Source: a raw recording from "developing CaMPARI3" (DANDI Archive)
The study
CaMPARI is a fluorescent calcium sensor that violet light converts permanently from green to red while calcium is high. Its fluorescence also dims reversibly on binding calcium, the opposite sign to GCaMP. The authors expressed CaMPARI1 and candidate variants in mice with viral vectors and compared them by two-photon imaging of living visual cortex.

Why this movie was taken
It is one of many recordings made to compare variants. Living mouse phpV14-2 (P60, sex unknown) expresses CaMPARI1 variant 14 after retro-orbital injection of a PHP.N-capsid virus. Visual cortex, 80 µm deep by the recording's name, 950 nm excitation, during visual stimulation (type and timing not stored). Left: fluorescence, darker when calcium rises. Right: same area, fall below each pixel's 85th percentile in this clip in estimated noise units, 1 (black) to 10 (white), so dimming appears bright. 150 frames, 0-59.6 s, each averaging 12 raw frames taken at 30 Hz (0.4 s); smoothed in time and space. The crop (172x172 of 512x512 px, enlarged 2-fold) and excerpt were chosen using the authors' traces, not at random. Scale not recorded; orientation uncertain. Motion and bleaching are uncorrected; faint flickering mottle is noise, and movement, bleaching, stray light or vessel shadows can also show.

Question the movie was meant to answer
Does this variant's fluorescence change during visual stimulation, and if so where, when and how strongly?

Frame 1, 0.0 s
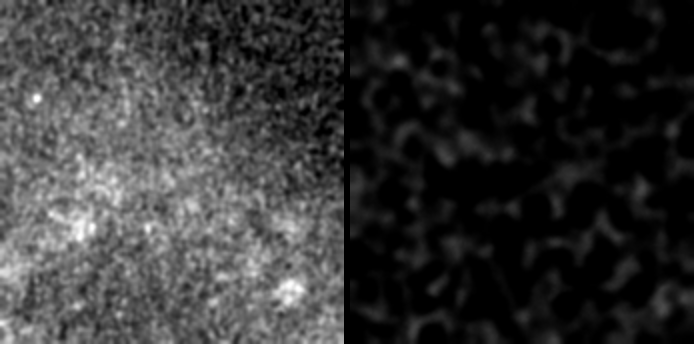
This is the superficial cortex of a living mouse. If the 80 µm depth is right, it is probably layer 1, where few cell bodies sit among the apical dendrite tufts of deeper pyramidal neurons, local interneuron processes and incoming axons. Visual input reaches these neurons through synapses. Depolarization and spikes then open voltage-gated calcium channels, and NMDA receptors add calcium at active synapses. Pumps, exchangers and buffers bring it back down. CaMPARI1 variant 14, delivered through the blood by a neuron-favouring capsid, should dim as it binds this calcium and recover as calcium clears. The experiment asks whether visual stimulation drives enough calcium into these neurons to dim it measurably.

For now the tissue looks close to its resting state. The sensor gives a diffuse, grainy glow, as expected from densely packed fine processes, with a few brighter patches that could be small somata or thick dendrites. One tiny, intense spot may be a process seen end-on or an autofluorescent granule. A dim corner probably reflects weak expression or a shadowing vessel. The fall map holds only faint, scattered mottle with no cell-shaped focus, so no calcium rise stands out from noise, although weak activity could be hidden.

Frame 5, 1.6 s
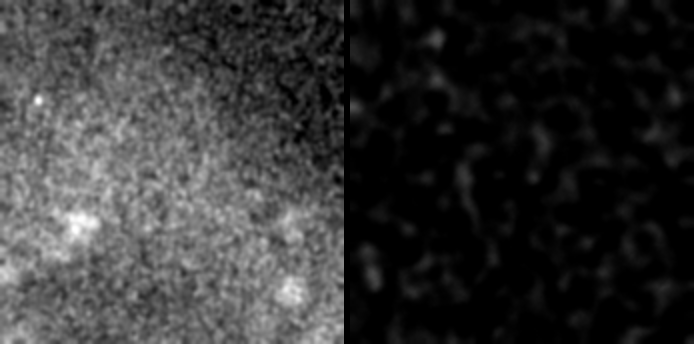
The superficial neuropil stays close to baseline, with no convincing calcium rise over these 1.6 s. If many dendrites or axons had taken in calcium together, variant 14 should have dimmed across a coherent region or along a recognisable process, but the diffuse glow persists and the fall map holds only faint, shifting mottle. One weak streak, beside the brightest patch, lies where the grainy glow thinned slightly. A brief dendritic signal is possible there, but it is no stronger than the surrounding noise.

The clearest change runs the other way: that patch, perhaps a small soma or thick dendrite, becomes brighter and more compact. Calcium leaving the sensor would brighten it, but a slight tissue movement, for example from breathing or heartbeat, is at least as likely, because the tiny intense spot shifts slightly and nearby fine features fade. Stimulus timing is unknown, so this quiet stretch does not show that the variant fails to respond.

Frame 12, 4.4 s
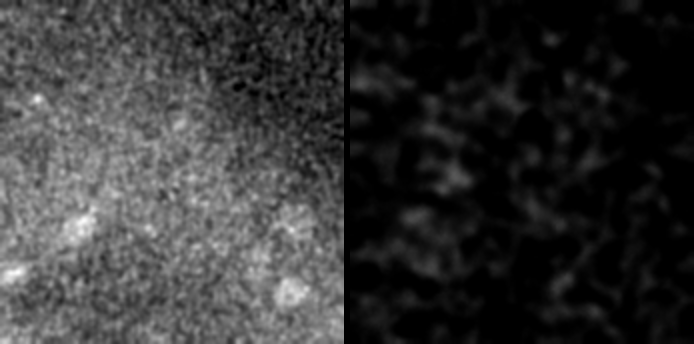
The neuropil may be starting a weak, shared calcium rise. The fall map is quietest at 3.2 s, then between 3.6 and 4.4 s patchy dimming spreads through the better-labelled tissue, strongest above and around the brightest patch, while the poorly labelled corner stays mostly dark. Many axons and dendrites taking in calcium together, by synaptic drive or spiking, would dim variant 14 diffusely like this, without outlining a single cell. The dimming is faint, and stimulus timing is unknown, so a visual response is only a possibility.

Tissue movement is the main rival. Before the dimming spreads, the brightest patch loosens and stretches, and a thin, process-like line appears between it and a neighbouring bright structure. Calcium would not redraw outlines this way, but a small focal shift would, and that also favours movement for the earlier brightening. The rounded, soma-like profile at the opposite side shows no clear dimming, so no individual cell has convincingly responded.

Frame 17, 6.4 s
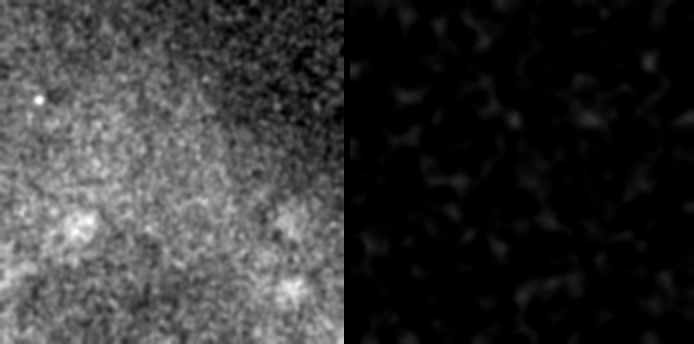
The possible shared calcium rise ebbs. The neuropil's patchy dimming is still visible at 4.8 s, weakens by 5.2 s and is mostly gone by 5.6-6.4 s, as the diffuse glow recovers. If calcium caused it, pumps and exchangers would be clearing calcium from many fine processes, and variant 14 would brighten as it released its calcium. The whole episode lasted roughly two seconds, though the temporal smoothing blurs its true onset and decay.

Movement has gained ground as the explanation. During the recovery, the tiny intense spot becomes sharper and brighter, while the bright structure at the tissue edge beyond the brightest patch spreads and fades, and the line linking it to that patch blurs. Such opposite changes fit a small shift in depth better than one common calcium signal. The brightest patch and the rounded, soma-like profile both persist without clear cell-shaped dimming, so there is still no convincing response from an individual cell.

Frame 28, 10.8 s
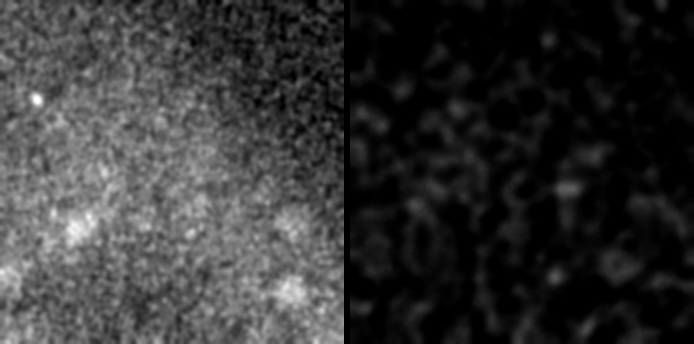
The neuropil stays near baseline for about three seconds, then dims again, perhaps with a second weak calcium rise shared by many fine processes. The fall map is almost empty at 7.2 s and holds only scattered mottle through 9.2 s. It fills slightly by 10.0 s, and by 10.8 s patchy dimming covers much of the better-labelled tissue as its glow drops. If this is calcium, synaptic drive or spiking is loading many dendrites and axons faster than pumps clear them. Recurrence about six seconds after the first episode would suit repeated stimulation, but two episodes without stimulus times cannot show that.

The poorly labelled corner stays mostly dark, but this is weak evidence for calcium, since tissue with little sensor could hardly report any fall. Movement also remains likely: the process-like line beside the brightest patch returns around 8.0 s and then breaks up, and the tiny intense spot changes shape. The brightest patch and the rounded, soma-like profile persist, so no individual cell has clearly responded.

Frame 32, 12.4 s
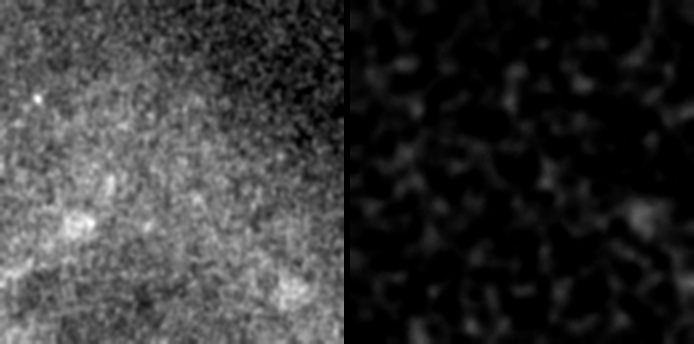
One small soma, or thick dendrite, may now be taking in calcium, the first dimming in this movie with a cell-like outline. A rounded profile beside the previously noted soma-like one is distinct at 10.8-11.2 s, fades from 11.6 s and nearly merges with the neuropil by 12.4 s. A compact fall-map focus matches it, faint at 12.0 s and clearer at 12.4 s. Spiking that opens voltage-gated calcium channels could dim variant 14 in one cell while its neighbour, still visible though less crisp, stays brighter.

Meanwhile, the shared neuropil dimming persists through 11.6 s and then thins, as if calcium were clearing from many fine processes. A shift in depth could explain both changes: the tiny intense spot shrinks and dims, and the line from the brightest patch to the tissue edge sharpens at 11.6-12.0 s. Recovery of the fading profile without other structures moving would favour calcium.

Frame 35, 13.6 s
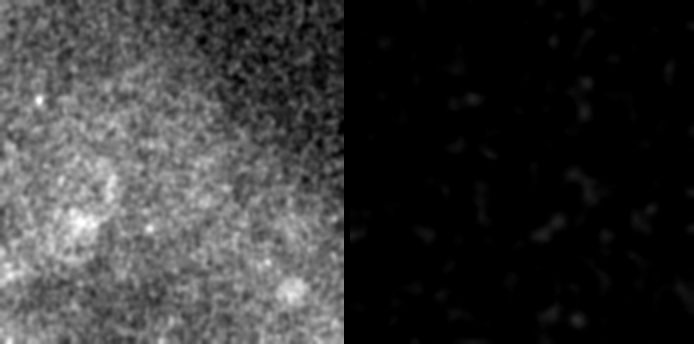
The candidate cell's calcium, if that is what dimmed it, peaks near 12.4-13.2 s and is only beginning to clear by 13.6 s. Its compact fall-map focus is strongest at 12.4-12.8 s, weaker at 13.2 s and nearly gone by 13.6 s. The cell nevertheless still stands out only a little more than half as well as usual from its surroundings at 13.6 s, so part of the focus vanishes because the whole area brightens. The focus outlasts the shared neuropil dimming, which is almost gone by 13.2 s. A spike burst, followed by pumps and exchangers lowering somatic calcium, could produce this sequence.

The dimming partly passes the movement test. At 12.8-13.2 s the rest of the tissue has returned to its usual appearance and the neighbouring soma-like profile is round and crisp, yet this cell alone stays dim. Some movement does occur: the brightest patch spreads from 13.2 s, a curved outline with a darker centre appears beside it, and the tissue slides sideways slightly. Calcium would not reveal new contours, so a depth shift may contribute. The ring might be a soma with sensor around its nucleus, but this is a guess.

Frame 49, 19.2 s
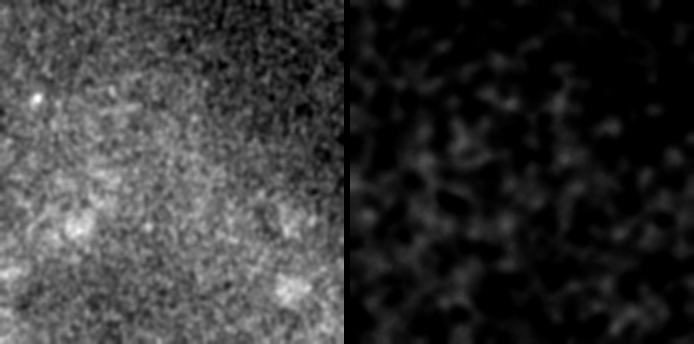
The neuropil rests for about five seconds, then dims across the better-labelled tissue in a third episode. The fall map holds only scattered mottle from 13.6 to 18.4 s, then fills with patches by 19.2 s as the diffuse glow drops. Many axons and dendrites loading with calcium together, through synaptic drive or spiking, could quench variant 14 this broadly. The gap since the second episode is longer than the one before it, so the spacing looks less regular than strictly periodic stimulation would give.

The candidate cell regains a rounded profile by 14.4-15.6 s and keeps it to 18.4 s, as cleared calcium would allow. At 19.2 s it is fainter and less compact, but without a matching cell-shaped focus, while its soma-like neighbour persists. The brightest patch also dims. The tiny intense spot shifts slightly, so movement remains possible. The earlier ring, gone by 15.6-16.4 s as the patch became compact, now looks less like a stable soma outline.

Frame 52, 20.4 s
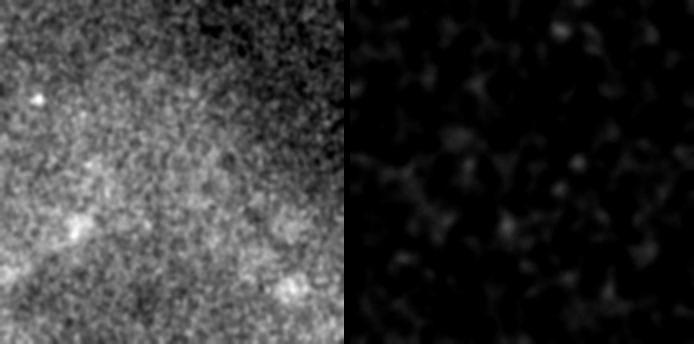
The third shared calcium rise, if it is one, clears within about a second: the neuropil's patchy dimming holds through 19.6 s, thins at 20.0 s and is mostly gone by 20.4 s as its glow recovers. Pumps and exchangers lowering calcium across many fine processes could do this.

One small site follows a different course. A compact focus stands out at 19.6 s beside a faint bright punctum in the neuropil, stays strong at 20.0 s and fades by 20.4 s. It has no soma outline and is not the earlier candidate cell, so a calcium rise in a short dendritic stretch is possible, perhaps a local synaptic or spike-driven event. One brief focus could also be noise or a process slipping out of focus.

Movement still contributes, probably: the brightest patch narrows where its inner flank dims, and its edge toward the tissue border sharpens. The candidate cell regains a broader, rounded glow by 20.4 s, without a clear preceding cell-shaped focus.

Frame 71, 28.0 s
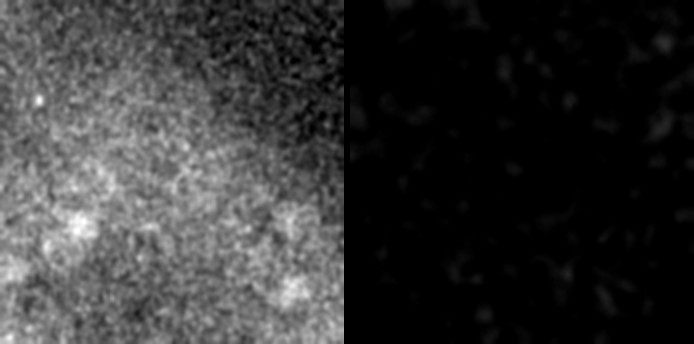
The neuropil rests near baseline for about four seconds, then dims in a fourth weak, shared episode that could be calcium entering many axons and dendrites together. Its fall map holds only sparse mottle at 21.6-24.0 s, fills broadly at 25.6 s, and is nearly empty again at 26.8-28.0 s as the glow recovers, consistent with pumps and exchangers clearing calcium. The onset falls about six seconds after the third episode, close to the first interval but shorter than the second, so a stimulus rhythm is still only a guess.

Movement still limits that reading. A curved band around a darker centre appears just above the brightest patch by 22.8-24.0 s, is lost at 25.6 s and partly returns by 28.0 s. Its recurrence suggests a real process or soma margin moving through focus. The punctum beside the 19.6 s focus also disappears at 26.8 s, when the fall map is quiet, which weakens the case for a local calcium event there. No individual cell responds clearly.

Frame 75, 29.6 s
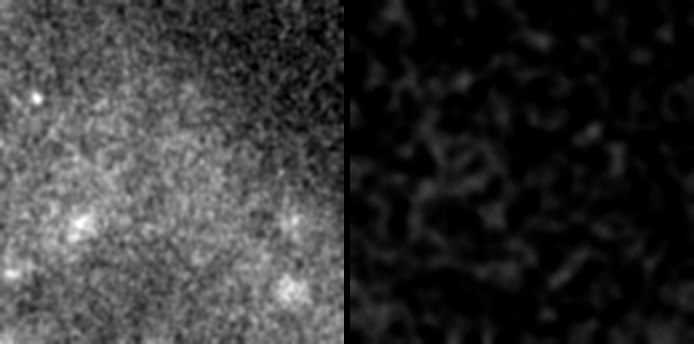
The neuropil stays at rest until 28.8 s, then begins a fifth weak, shared dimming, with patches appearing at 29.2 s and filling much of the better-labelled tissue by 29.6 s. Calcium entering many axons and dendrites together could quench variant 14 this way. However, it comes only about four seconds after the fourth episode, so the gaps now range from roughly four to eight seconds, which argues against a single regular rhythm.

Movement gains further support. The tissue slides sideways as the neuropil dims, in the same direction as during the second and third episodes. The curved band above the brightest patch is distinct at 28.4 s and dissolves, as it did in the fourth episode. Meanwhile the structure at the tissue edge tightens from a diffuse glow into a small bright spot. A calcium rise could darken the band but not brighten that spot or move the tissue, so a depth shift probably contributes to the shared dimming too. The candidate cell softens only slightly, by about 2%, and stands out normally from its surroundings again by 29.6 s. Its soma-like neighbour also persists, so no individual cell clearly responds.

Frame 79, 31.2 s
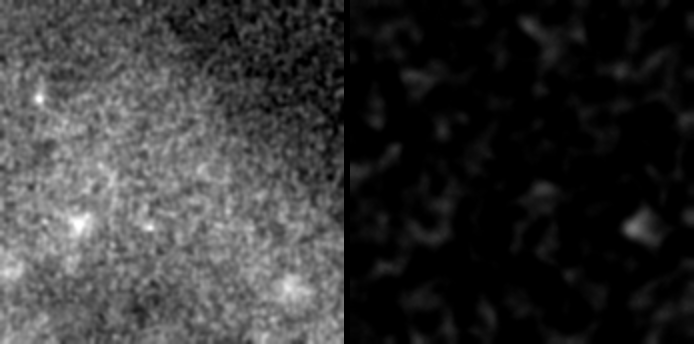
The candidate cell may be taking in calcium a second time, about 18 seconds after its first dimming. Its rounded profile is still visible at 30.0 s, with its usual contrast over the surroundings, breaks up at 30.4 s and nearly merges into the neuropil by 31.2 s, while a compact fall-map focus appears at its position at 30.8 s and strengthens. Spiking that opens voltage-gated channels could quench variant 14 in this soma while its soma-like neighbour stays visible.

As at 12.4-12.8 s, the focus grows as the shared dimming ends: neuropil patches persist through 30.4 s and are mostly gone by 31.2 s, as if calcium were clearing there. The repeat, with almost the same depth as the first, strengthens the case for a real cellular event, but not for a visual response. A depth shift remains a rival, because the spot at the tissue edge spreads and blurs while a punctum emerges beyond the brightest patch.

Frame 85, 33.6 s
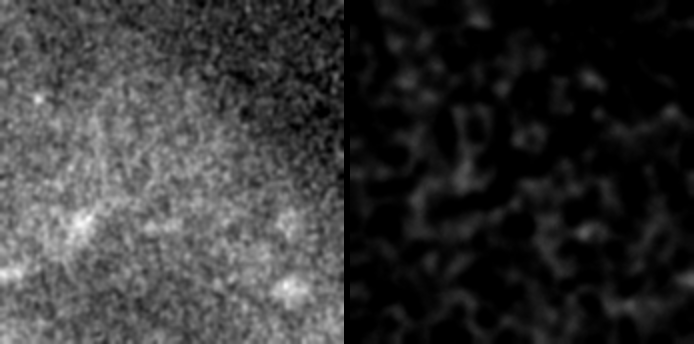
The candidate cell's second calcium signal, if real, largely clears within about a second and a half. Its fall-map focus stays strong at 31.6 s, weakens at 32.0 s and is no longer compact by 32.4 s, while its rounded profile returns, as expected if pumps and exchangers lower somatic calcium and variant 14 brightens. This recovery passes the movement test better than the first: through 32.4 s the tiny intense spot and the brightest patch keep their shapes, although a nearby punctum blurs and the tissue-edge structure tightens.

The neuropil then dims in a sixth shared episode, from 32.8 s and more strongly by 33.6 s, perhaps as calcium enters many fine processes. The candidate cell's recovery stalls meanwhile: it dims again by about 1% at 33.2 s, and its crisper look at 33.6 s comes partly from the darker surroundings. Whatever dims the neuropil therefore reaches this cell too, but far more weakly than its own two events. Movement returns as a rival, because the brightest patch stretches into a curved band and the tiny spot fades. A small focus in the neuropil from 33.2 s has no soma outline and remains unassigned.

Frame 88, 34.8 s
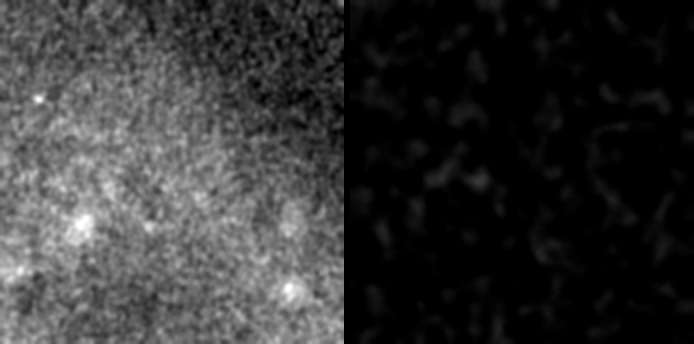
The sixth shared calcium rise, if it is one, clears within about a second: neuropil dimming persists at 34.0 s, thins at 34.4 s and is mostly gone by 34.8 s as the glow recovers. Pumps and exchangers lowering calcium in many fine processes would let variant 14 brighten this way.

The slowest dimming to clear is a narrow, branch-like track above the brightest patch, which breaks into two weak patches by 34.8 s. Calcium lingering in a dendritic branch is possible, but the track runs beside a faint, line-like process that is lost by 34.4 s, so a process leaving focus could leave the same mark.

Movement accompanies the recovery again. The brightest patch rounds up from its stretched band, the tiny intense spot sharpens, and the soma-like neighbour gains a tighter core. The candidate cell stays visible without a new cell-shaped focus, so its second signal does not resume here.

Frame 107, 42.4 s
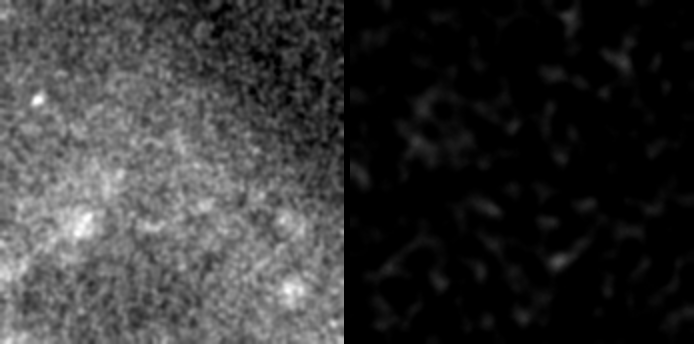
The neuropil's shared signal weakens over this stretch. A seventh, fainter dimming is deepest at 35.6-36.0 s and mostly recovered by 36.4-36.8 s, with loose patches lingering in parts of the neuropil to about 37.6 s. It could be a small calcium rise in many fine processes that pumps and exchangers then clear. The tissue stays near baseline through 41.2 s, with only a slight return of mottle by 42.4 s. Coming about two seconds after the sixth episode's low point, it argues further against a regular rhythm, and it barely exceeds noise.

The candidate cell shows no third signal. Its profile turns diffuse at 37.2 s and faint at 38.4 s, but without the compact fall-map focus of its two earlier dimmings, so fading alone is poor evidence of calcium entry. At 41.2-41.6 s it is crisp and slightly brighter while its soma-like neighbour dims by about 3-4%, recovering by 42.4 s. A small focus touches the neighbour's flank from 40.8 s but does not fill its outline. Opposite changes in adjacent cells probably reflect a tilt or depth shift, although a weak calcium rise in the neighbour is possible.

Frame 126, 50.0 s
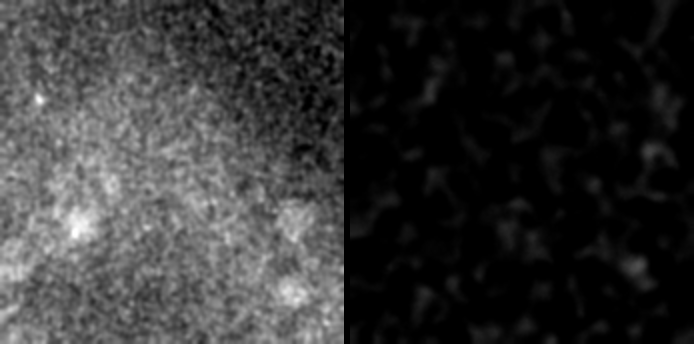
The neuropil dims twice more, weakly, with no strong calcium rise. The fall map is almost empty at 44.8 s, then the glow falls by about 2% in two shallow troughs, near 46.0-46.4 s and more clearly at 48.4 s, and recovers by 49.2-50.0 s. The second is about as deep as the first episode of the recording beside the brightest patch. Weak calcium entry in fine processes is possible. The tissue slides sideways at both troughs, as in several earlier episodes, and mottle reaches the poorly labelled corner, where little sensor is present to report calcium. Movement or noise therefore explains it at least as well, while bleaching does not, because the glow returns.

Both rounded, soma-like profiles persist, so neither repeats the fade into the neuropil seen in the candidate cell. At 50.0 s a compact fall-map focus appears between them, touching the edge of the more compact one. That cell looks slightly softer but keeps its outline. This could be calcium beginning to rise in a nearby process or at the cell's margin, but an edge-shaped fall also fits a small movement. The brightest patch, which widens at 44.8 s and tightens again afterward, shows that focus is still shifting.

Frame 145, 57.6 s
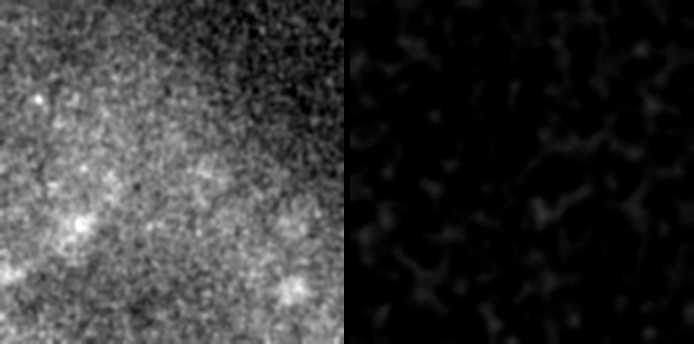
The neuropil shows one more broad dimming, possibly weak calcium entry shared by many axons and dendrites. The fall map is nearly empty at 53.6 s, fills with patches by 55.2 s, thins at 56.4 s and is mostly quiet by 57.6 s, as if pumps and exchangers were clearing the calcium. Some patches reach the poorly labelled corner. Movement accompanies this episode as it did the stronger earlier ones: the tissue slides sideways between 53.6 and 55.2 s, and a short process appears above the brightest patch, although the tiny intense spot stays crisp. Not every shift dims the neuropil, because at 51.2 s that spot fades and a punctum sharpens while the glow hardly changes.

The focus between the two rounded profiles is gone by 51.2 s. The more compact cell, the candidate's neighbour, then has its own brief dimming: it loses about 5% at 55.6-56.4 s, deepest at 56.0 s, with a small fall-map focus on it, and recovers by 57.2-57.6 s while the candidate cell keeps its contrast. A calcium rise in this neighbour is possible. However, the fall is shallower than the candidate's two, and similar local falls occur elsewhere in the tissue, so it could be noise or a small shift.

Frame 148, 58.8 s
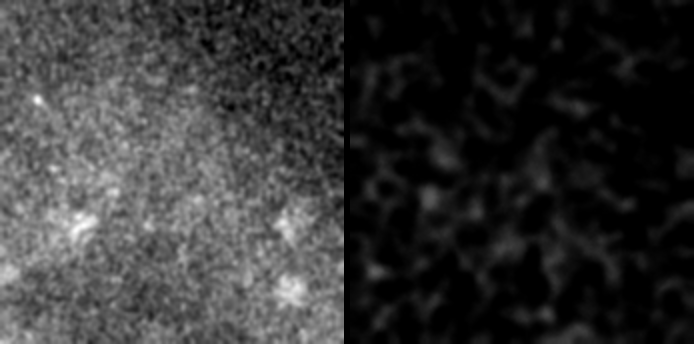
The neuropil begins another faint, shared dimming, perhaps as calcium enters many axons and dendrites through synaptic drive or spiking. It is quietest at 58.0 s, then loses some of its diffuse glow as loose fall-map patches appear at 58.4 s and spread by 58.8 s. They are strongest in the better-labelled tissue and sparse in the poorly labelled corner, where little sensor could report calcium. The onset is only about three to four seconds after the previous episode, so the spacing remains irregular.

Movement probably contributes again. As the neuropil dims, the brightest patch changes from a compact core into a short, split band, and the structure at the tissue edge softens, while the less compact rounded profile gains a sharper, brighter flank. Calcium entry would dim these structures, not add contours or brightness. The tiny intense spot stays visible, so any shift is small. Both rounded profiles persist without a cell-shaped focus, so neither cell clearly responds.

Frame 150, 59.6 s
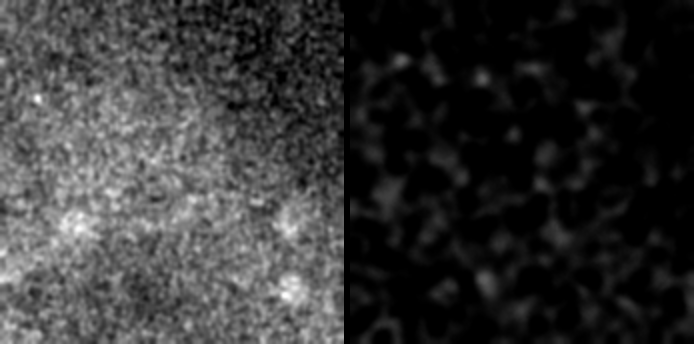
The neuropil's last shared dimming does not build into a clear calcium rise before the recording ends. Its loose patches hold through 59.2 s, then break into small scattered foci by 59.6 s, some near or inside the poorly labelled corner. Calcium may be starting to clear from fine processes, but the tissue also looks grainier in this final frame, where smoothing probably has fewer frames to draw on, so noise explains much of the break-up. One compact focus, in the dimmer neuropil below the brightest patch, strengthens across all three frames, but it has no soma outline and its course is cut off.

The brightest patch rounds up again from its split band, so focus probably still shifts. Both rounded profiles persist without a cell-shaped focus.

Over the minute, the best evidence that variant 14 reports calcium remains the candidate cell's two dimmings, near 12-13 and 31 s. The faint, irregular neuropil episodes are less secure, and without stimulus times neither can be called a visual response.

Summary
Superficial cortical neurons receive input through synapses. Depolarization opens voltage-gated calcium channels, and pumps and exchangers then clear the calcium. Variant 14 should dim as it binds calcium and brighten as it releases it.

The neuropil dimmed faintly and broadly, by about 1-4%, for one to two seconds at a time, around 4, 11-12, 19, 25.6, 30, 33.6 and 55 s, with weaker episodes near 36, 46-48 and 58.8 s. Shared calcium entry into axons and dendrites is possible. However, in most episodes, including the strongest, the tissue slid slightly sideways in one direction as it dimmed, so movement probably explains much of this.

One rounded, soma-like cell behaved more specifically. It nearly faded into the neuropil with a matching fall-map focus at 12.0-13.2 s, recovered by about 15 s, and faded again at 30.8-31.6 s, largely recovering by 32.4 s. Its neighbour stayed visible both times. Spiking followed by calcium clearance would explain this. The neighbour had one shallower dimming of its own, about 5% at 56.0 s, too small to separate from noise or movement. There was no lasting bleaching.

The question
Partly answered. Variant 14 probably changed fluorescence in one cell, in two compact, reversible dimmings (12.0-13.2 and 30.8-31.6 s) lasting roughly two seconds. These were the two deepest local falls in the clip. Each cut the cell's displayed fluorescence by about 8% and its contrast over the surroundings by more than half. Any detector offset would make the true percentage larger. For CaMPARI1 in mouse visual cortex, typical peak responses to gratings are near 10% (PMC9871923). Neither fall is predicted by the changes in neighbouring structures, and the tissue lay displaced differently in the two events, so a focus shift is unlikely for both but not excluded. The neuropil episodes are much less secure. Without stimulus times, no change can be called a visual response, and quiet cells cannot be called unresponsive. Permanent conversion was not shown.

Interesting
1. The candidate cell's dimming twice peaked as the shared neuropil dimming faded. If real, it could be a sparsely firing layer 1 interneuron recruited late. Each dip half-recovered in about a second, faster than a clearly responding cell with the same variant in another mouse (about two seconds) and than purified CaMPARI1, which releases calcium at 0.29 per second (PMC6202339). Confidence is moderate that the dips are real, and low for their cause, with only two events. Motion-corrected repeats with cell-attached recording and an interneuron marker would test this.

2. The neuropil brightness followed the tissue's sideways position (correlation about 0.7). Brain movement, arousal that drives both movement and calcium, or blood-volume changes absorbing light could each cause this. Confidence in calcium is low. Record pupil, running and vessel diameter, and compare with a calcium-insensitive fluorophore in the same tissue.

3. A curved band beside the brightest patch repeatedly appeared and vanished (22.8-28.4 s), often losing clarity as the neuropil dimmed. It could be a soma margin or dendrite crossing the focal plane. Movement seems likely, its identity uncertain. A structural z-stack and fast volumetric imaging would separate depth shifts from calcium.

